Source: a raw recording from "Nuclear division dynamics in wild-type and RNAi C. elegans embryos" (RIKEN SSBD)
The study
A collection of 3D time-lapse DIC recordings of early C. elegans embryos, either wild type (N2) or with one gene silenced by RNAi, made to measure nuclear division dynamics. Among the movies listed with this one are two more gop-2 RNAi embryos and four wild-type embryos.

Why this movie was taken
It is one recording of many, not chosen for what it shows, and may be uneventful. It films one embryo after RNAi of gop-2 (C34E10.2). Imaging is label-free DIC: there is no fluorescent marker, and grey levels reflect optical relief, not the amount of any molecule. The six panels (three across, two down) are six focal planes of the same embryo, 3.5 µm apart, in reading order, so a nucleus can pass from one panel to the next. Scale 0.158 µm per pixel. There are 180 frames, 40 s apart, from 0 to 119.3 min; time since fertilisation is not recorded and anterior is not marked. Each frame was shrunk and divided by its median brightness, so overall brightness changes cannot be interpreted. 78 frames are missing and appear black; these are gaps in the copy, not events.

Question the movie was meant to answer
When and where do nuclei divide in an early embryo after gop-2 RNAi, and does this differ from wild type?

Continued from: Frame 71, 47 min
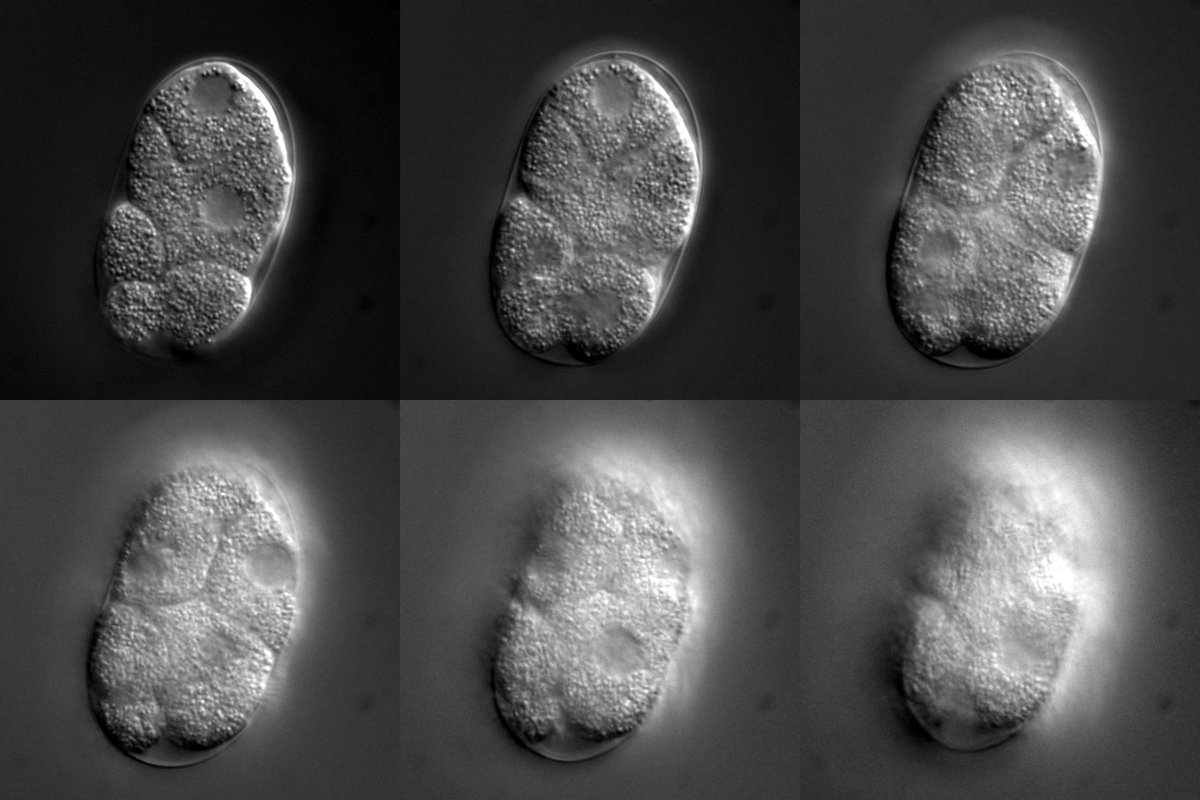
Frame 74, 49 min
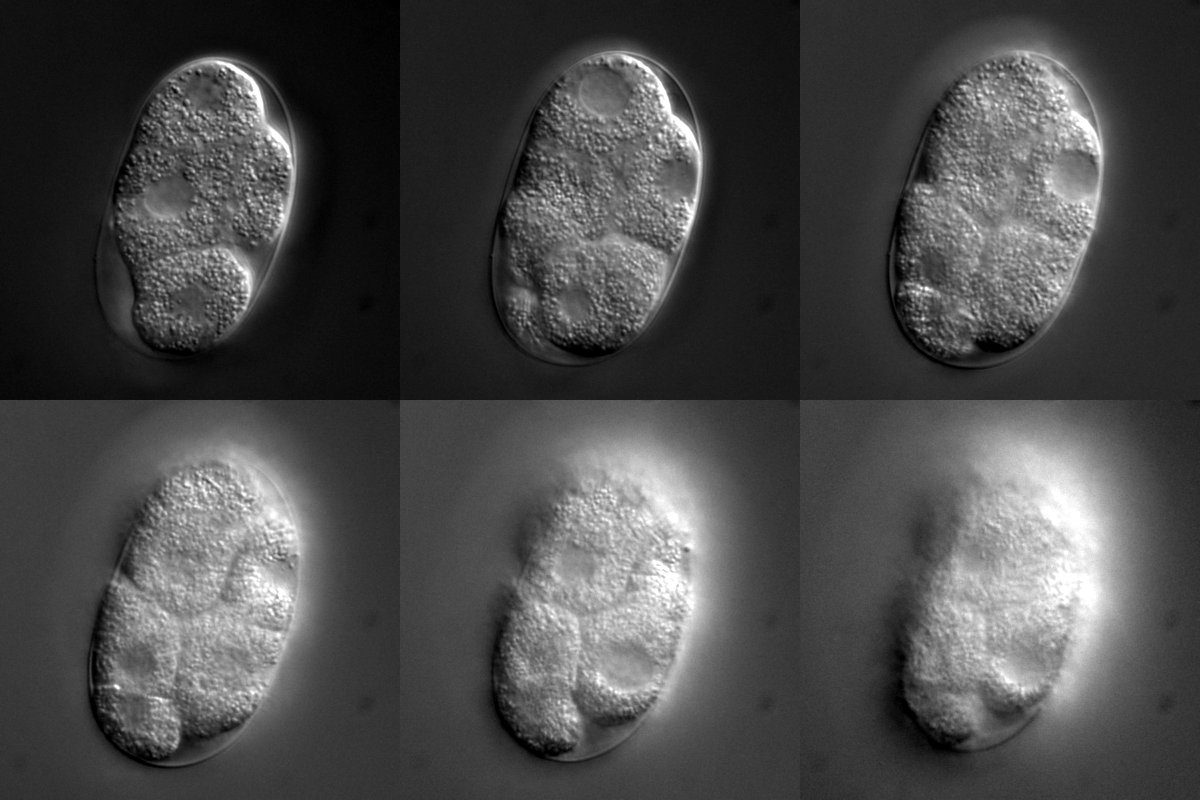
The embryo has rolled partway about its long axis, without any new division, while its eight cells stay in or near interphase. The neighbouring cells move together: E and P3 have sunk from the shallowest planes into the third to fifth, the superficial mid-body AB cell has slid about 8 µm toward the flank they left, and the AB nucleus on the opposite flank has risen. The deep anterior nucleus, which belongs to MS, has shifted about 6 µm the opposite way from the superficial one, as expected for a roll rather than individual migrations. This brings C uppermost, so the view is turning dorsal. Mounted wild-type embryos also often roll, probably as the changing arrangement of cells resettles under compression. I cannot tell whether the shell turned too.

C now has a distinct round nucleus and continuous boundaries separate it from P3, supporting completed P2 cytokinesis. AB nuclei remain large and intact, and P3's nucleus is unclear. The roll alone is not evidence of a gop-2 defect, but nuclear positions must be corrected for it before comparison with wild type.

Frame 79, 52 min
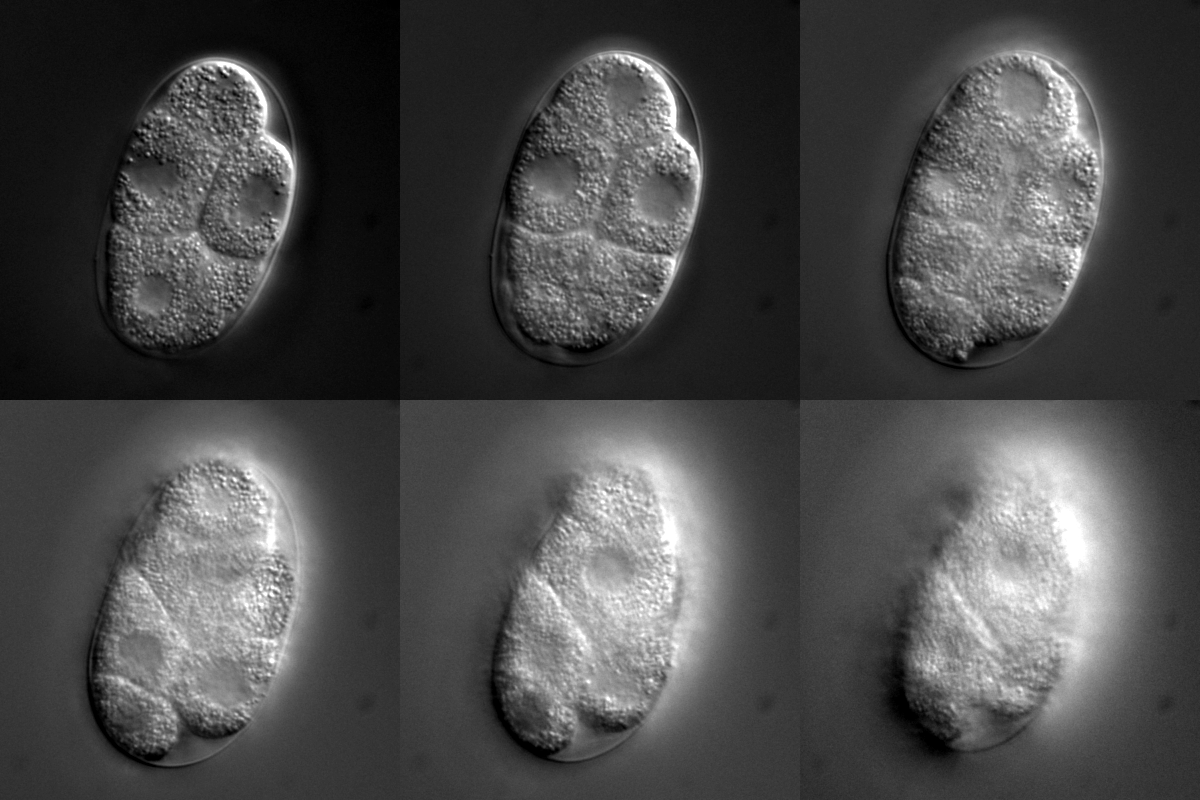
The embryo has kept rolling about its long axis and settled toward a dorsal view, still at eight cells. The movement was mostly done by 51 min and slowed afterwards. Superficial and deep nuclei again shift in opposite directions, while the nucleus on the once-deep flank has risen, so this extends the same roll. Two AB cells now lie side by side in the shallowest planes with nuclei at matching depth, bordered behind by C. By descent one is the shallow ABp daughter, presumably ABpl, and the other the deep ABa daughter that the roll lifted, presumably ABar; in wild type ABar also reaches back to touch C. The second ABp daughter, presumably ABpr, stays deep beneath C.

C has also broadened across the posterior dorsal side, filling the gap above E and P3, probably through relaxation of its rounded cortex and adhesion to its neighbours. P3 now shows a clearer nucleus-like clearing. MS lies deep at mid-body, separated from E by an oblique boundary.

AB nuclei remain large and intact, with no furrow, so their next division has not visibly begun. No gop-2 defect is evident.

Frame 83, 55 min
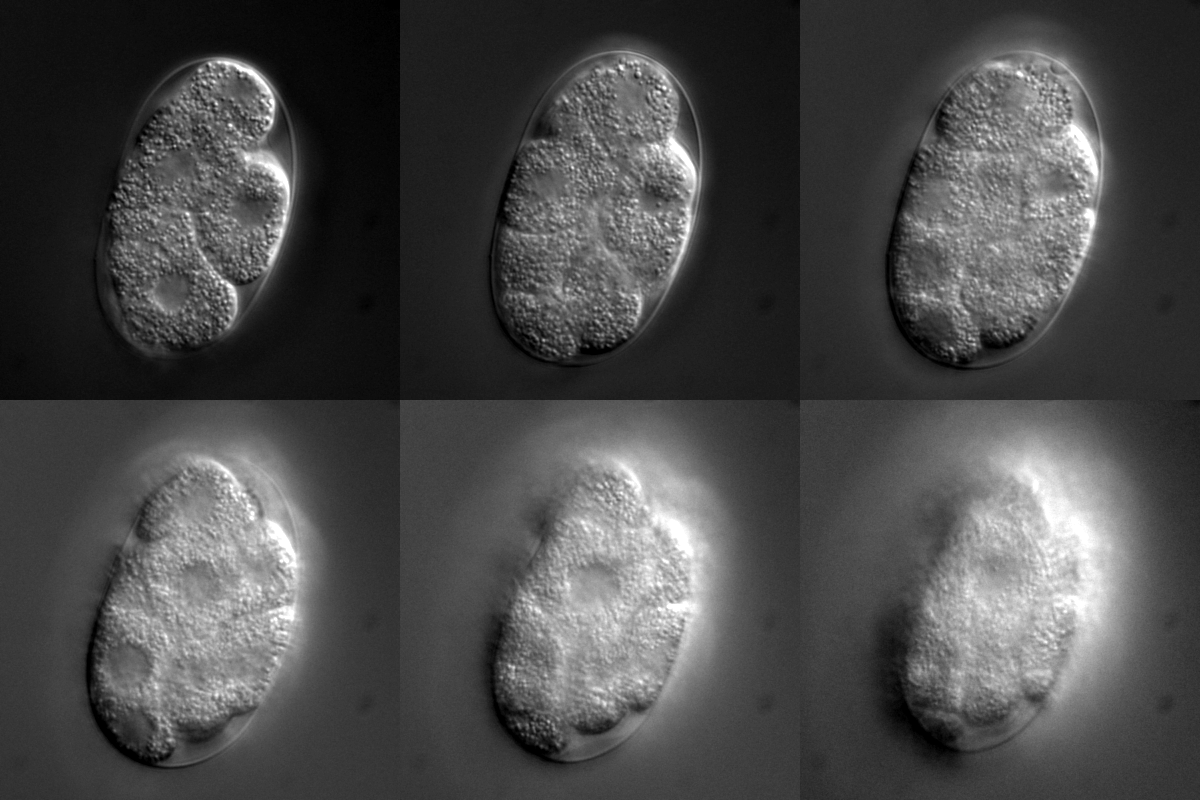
The AB cells have entered their next mitosis together, while most P1 descendants remain in interphase. The two dorsal mid-body AB nuclei were sharp-rimmed at 52 min, then became diffuse, the first by 53 min and its neighbour by 54 min. The anterior AB nucleus blurred next. The fourth AB cell, deep beneath C and beside E, kept a clear nucleus until 53 min and lost it by 54 min. This loss fits envelope breakdown and granules entering the former nuclear space.

The AB cells then changed shape quickly: clefts deepened around the anterior cell, and the cell on the indented flank bulged outward and pushed posteriorly, displacing C. Mitotic cortical stiffening, or early anaphase elongation, probably drives this. I cannot yet tell new furrows from deepened old boundaries, so I do not count new daughters.

C, E and MS keep round, distinct nuclei. MS's large nucleus, deep at mid-body, stays sharp while all four AB nuclei dissolve, which supports its identity. AB again leads, with no evident gop-2 defect.

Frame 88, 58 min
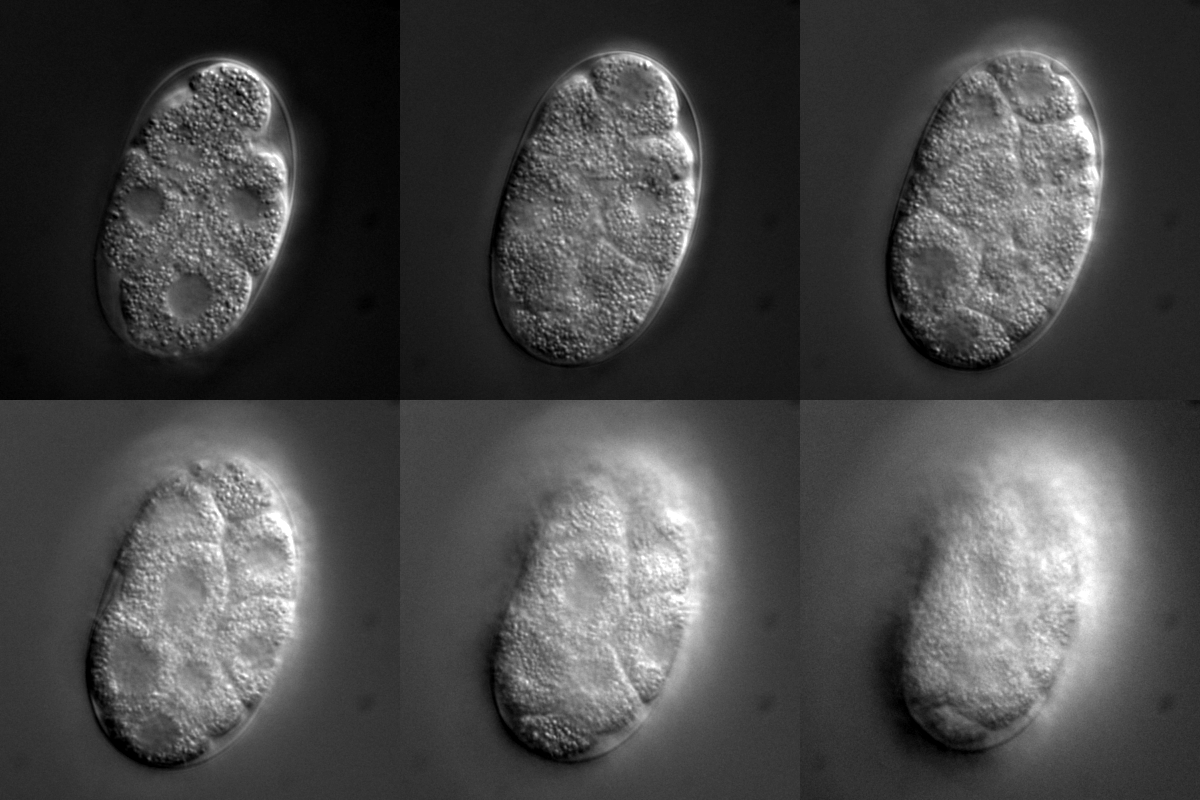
The AB cells have finished their synchronous division, taking the embryo to about the twelve-cell stage. Clefts around the anterior cell deepened first and by 56–57 min became boundaries between neighbours, so at least some clefts I left open at 55 min were true furrows. Small round nuclei then appeared at the anterior end, on both dorsal flanks, along the once-indented flank in deeper planes and, from 56 min, deep beneath C beside E, as expected when envelopes re-form. I can place about eight AB nuclei, the complete set, though two are faint.

The daughters have flattened against their neighbours. The bulge on the indented flank has subsided, C has spread back beneath it, and the gap beside P3 has closed, probably as mitotic cortical tension fell and adhesion took over.

MS, E and C keep large, intact nuclei; C's has grown, while P3's remains visible, so none has visibly divided. This matches the wild-type order, with no evident gop-2 defect. MS and E should divide next.

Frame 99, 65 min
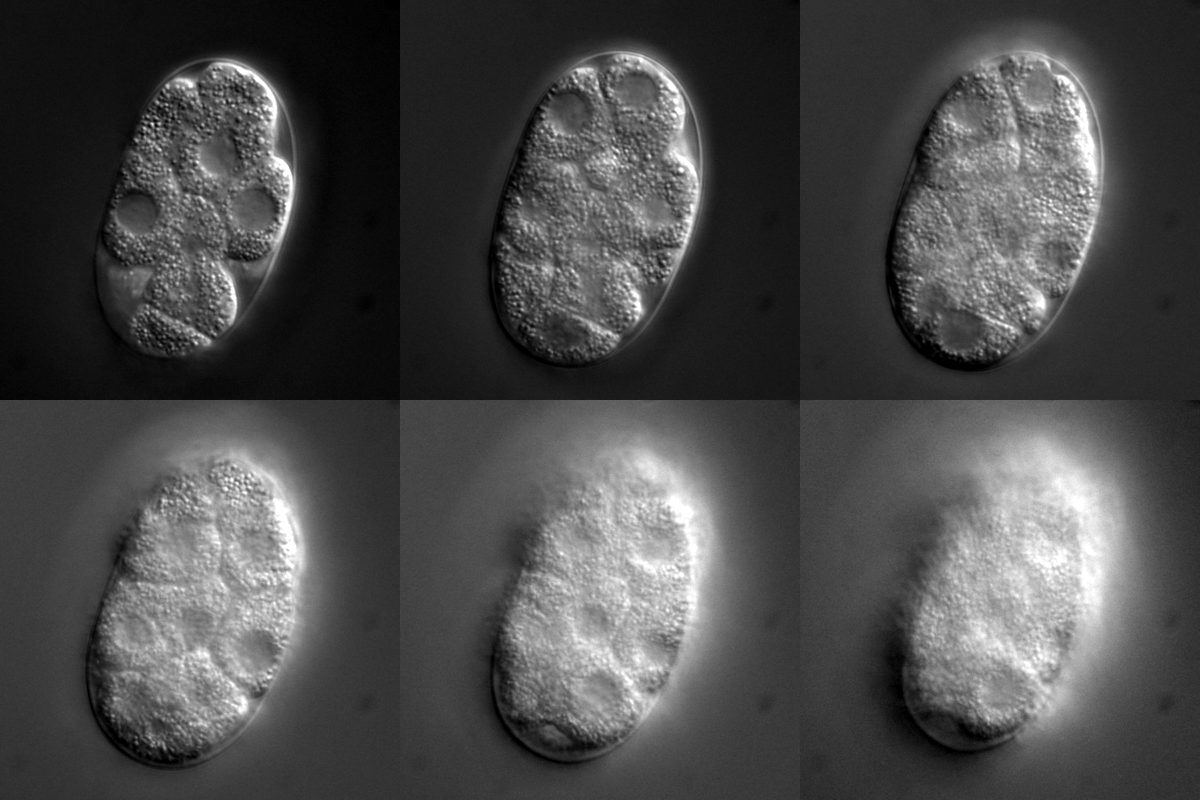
MS and E have divided in turn and C is now in mitosis, so the P1 descendants follow the AB cells as predicted. MS lost its sharp nuclear rim by 59 min, and a flank cleft cut in by 61 min, when E's nucleus had only just blurred. Boundaries and small deep nuclei then appeared between 63 and 65 min, as expected when envelopes re-form. I cannot assign each of these nuclei to MS or E daughters, but the embryo is probably at fourteen cells.

C kept a round nucleus until 63 min, lost it by 64 min, and is now elongated front to back with clefts at its sides and a linear clearing, probably an anaphase spindle. Closure is not visible. P3's nucleus has grown and stays intact, so it lags furthest.

The AB nuclei have grown large and sharp again, as expected between divisions. The MS–E–C order matches wild type, with no evident gop-2 defect.

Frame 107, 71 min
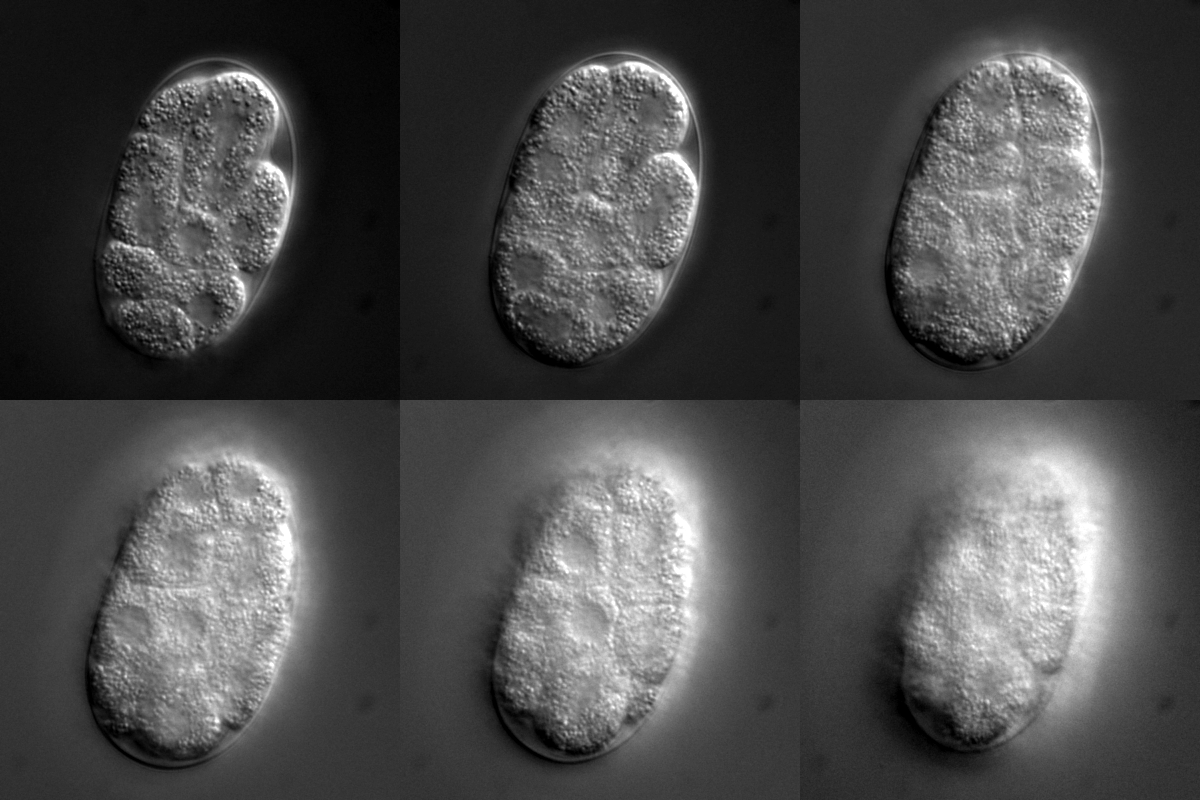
C has finished dividing, bringing the embryo to about fifteen cells, and the AB cells are now entering their next mitosis together. By 67-68 min a boundary separates C's anterior daughter, presumably Ca, wedged between the dorsal AB cells, from a posterior daughter, presumably Cp. Small clearings then sharpen into round nuclei in both, supporting my anaphase reading at 65 min.

The AB nuclei stayed large and mostly distinct through 69 min. By 71 min those at the anterior end and on both dorsal flanks have become diffuse, elongated clearings, and the deep posterior nucleus is no longer distinct. This fits near-synchronous envelope breakdown, about 17 minutes after the previous round, as expected with rapid cycles lacking substantial gap phases. Flank clefts have deepened, probably through mitotic rounding, but I see no certain new AB furrow.

Two deep central cells, probably MS or E descendants, retain crisp nuclei. P3 has shifted into shallower planes, and its nucleus, large and clear until 69 min, has become smaller and ragged, so it is probably entering mitosis about 26 minutes after P2 did. AB still leads, with no evident gop-2 defect.

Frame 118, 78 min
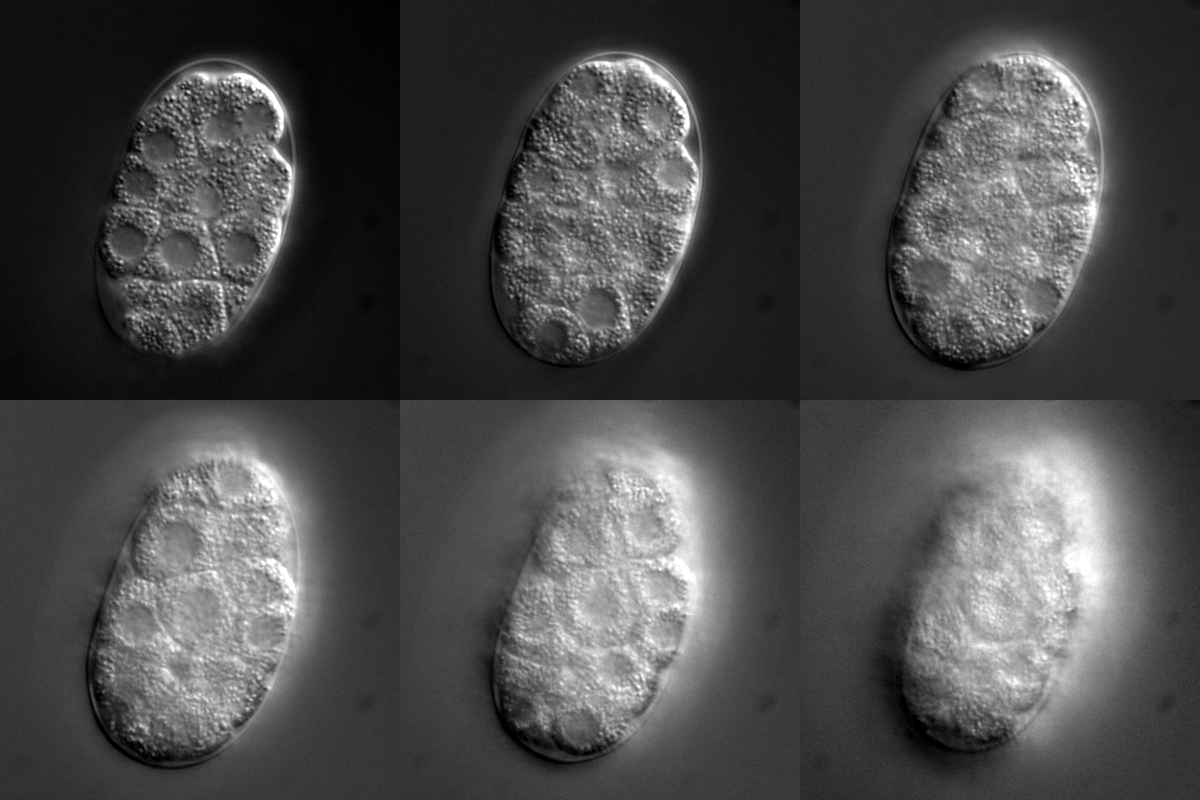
The AB cells and P3 have completed their divisions, bringing the embryo to about 24 cells, and the AB daughters are now in interphase. Clefts appeared on the flank and at the anterior end by 72 min, and boundaries became clearer by 73 min. Small round nuclei then enlarged over the next few minutes as envelopes re-formed and nuclear import resumed. Sixteen AB nuclei are expected, but I cannot securely count all of them. Two anterior nuclei look unpartitioned in the shallowest plane, but a boundary in the next plane suggests separate cells rather than failed cytokinesis.

P3 rounded up and its nucleus dissolved at 72–73 min; by 75 min a small new nucleus had formed in the remaining shallow cell and was growing. Another small nucleus lies deeper beside it, so the spindle probably ran largely along the depth axis. The shallow daughter beside Cp is presumably D and the deep one, nearer the E cells, P4.

Ca keeps a crisp, enlarged nucleus between two dorsal AB cells. Cp's nucleus has sunk from the shallowest plane to the second by 77–78 min, probably as neighbours rearranged. The deep central cells, probably MS or E descendants, retain large nuclei; one now looks less sharply bounded, perhaps approaching mitosis. No gop-2 defect is evident.

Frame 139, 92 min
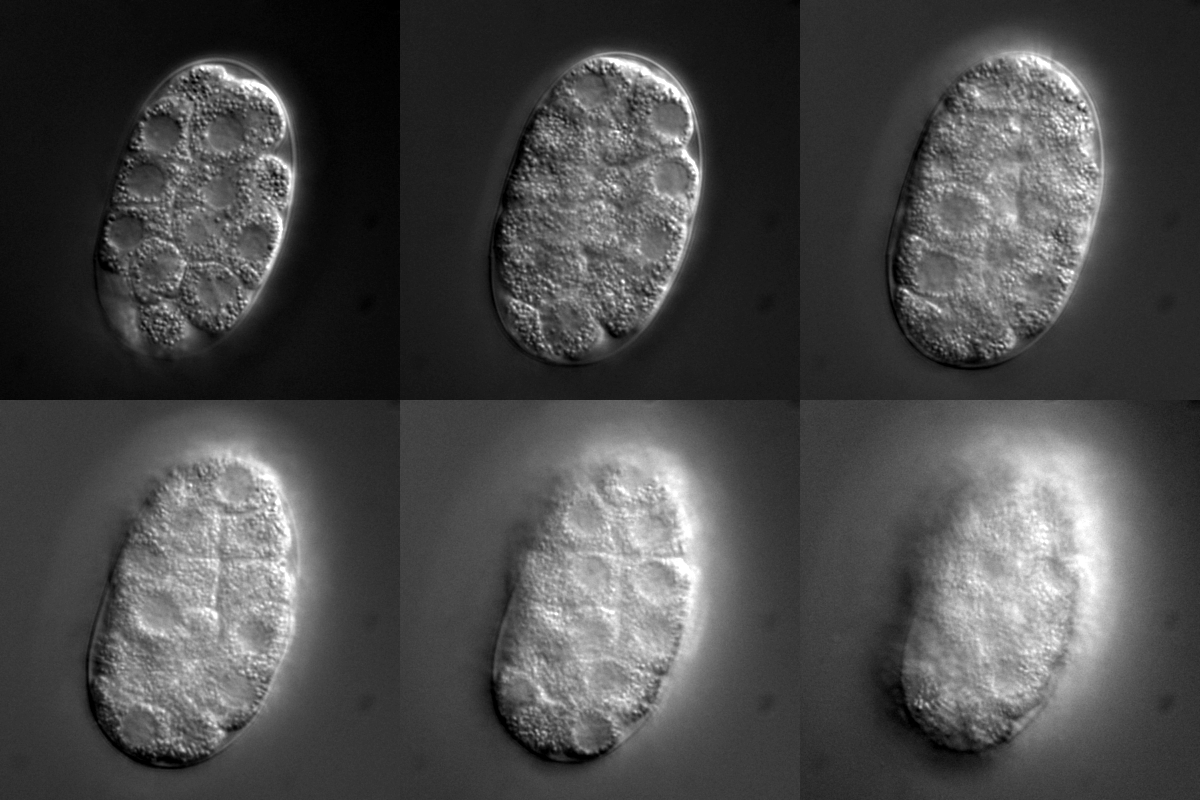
The P1 descendants have gone through further divisions, the MS daughters first and then the C daughters, while the AB cells stay in a longer interphase. The two large, deep central nuclei, anterior and mid-body, were lost by about 80 min. New boundaries and smaller nuclei followed at 83–85 min, then sharpened, leaving a two-sided array along a deep midline by 92 min. By position and order these are probably MS daughters dividing, about 21 minutes after MS.

Most AB nuclei remain large and intact 21 minutes after their last envelope breakdown, longer than the previous 17-minute interval, as expected when embryonic cycles lengthen.

Posteriorly, the Ca and Cp nuclei became granular at 88–89 min and were gone by 91 min. By 92 min small rounded cells separated by deep clefts occupy their place, some with small clearings, so both have probably divided, taking the embryo to about 28 cells. The presumed D nucleus has moved one plane deeper as these cells rearranged but is still intact.

Two large nuclei on the flank beside the MS group have stayed undivided since the E division. The anterior one has moved from the fourth toward the third plane by 92 min, probably Ea ingressing, since gastrulation normally starts around this stage. No gop-2 defect is evident.

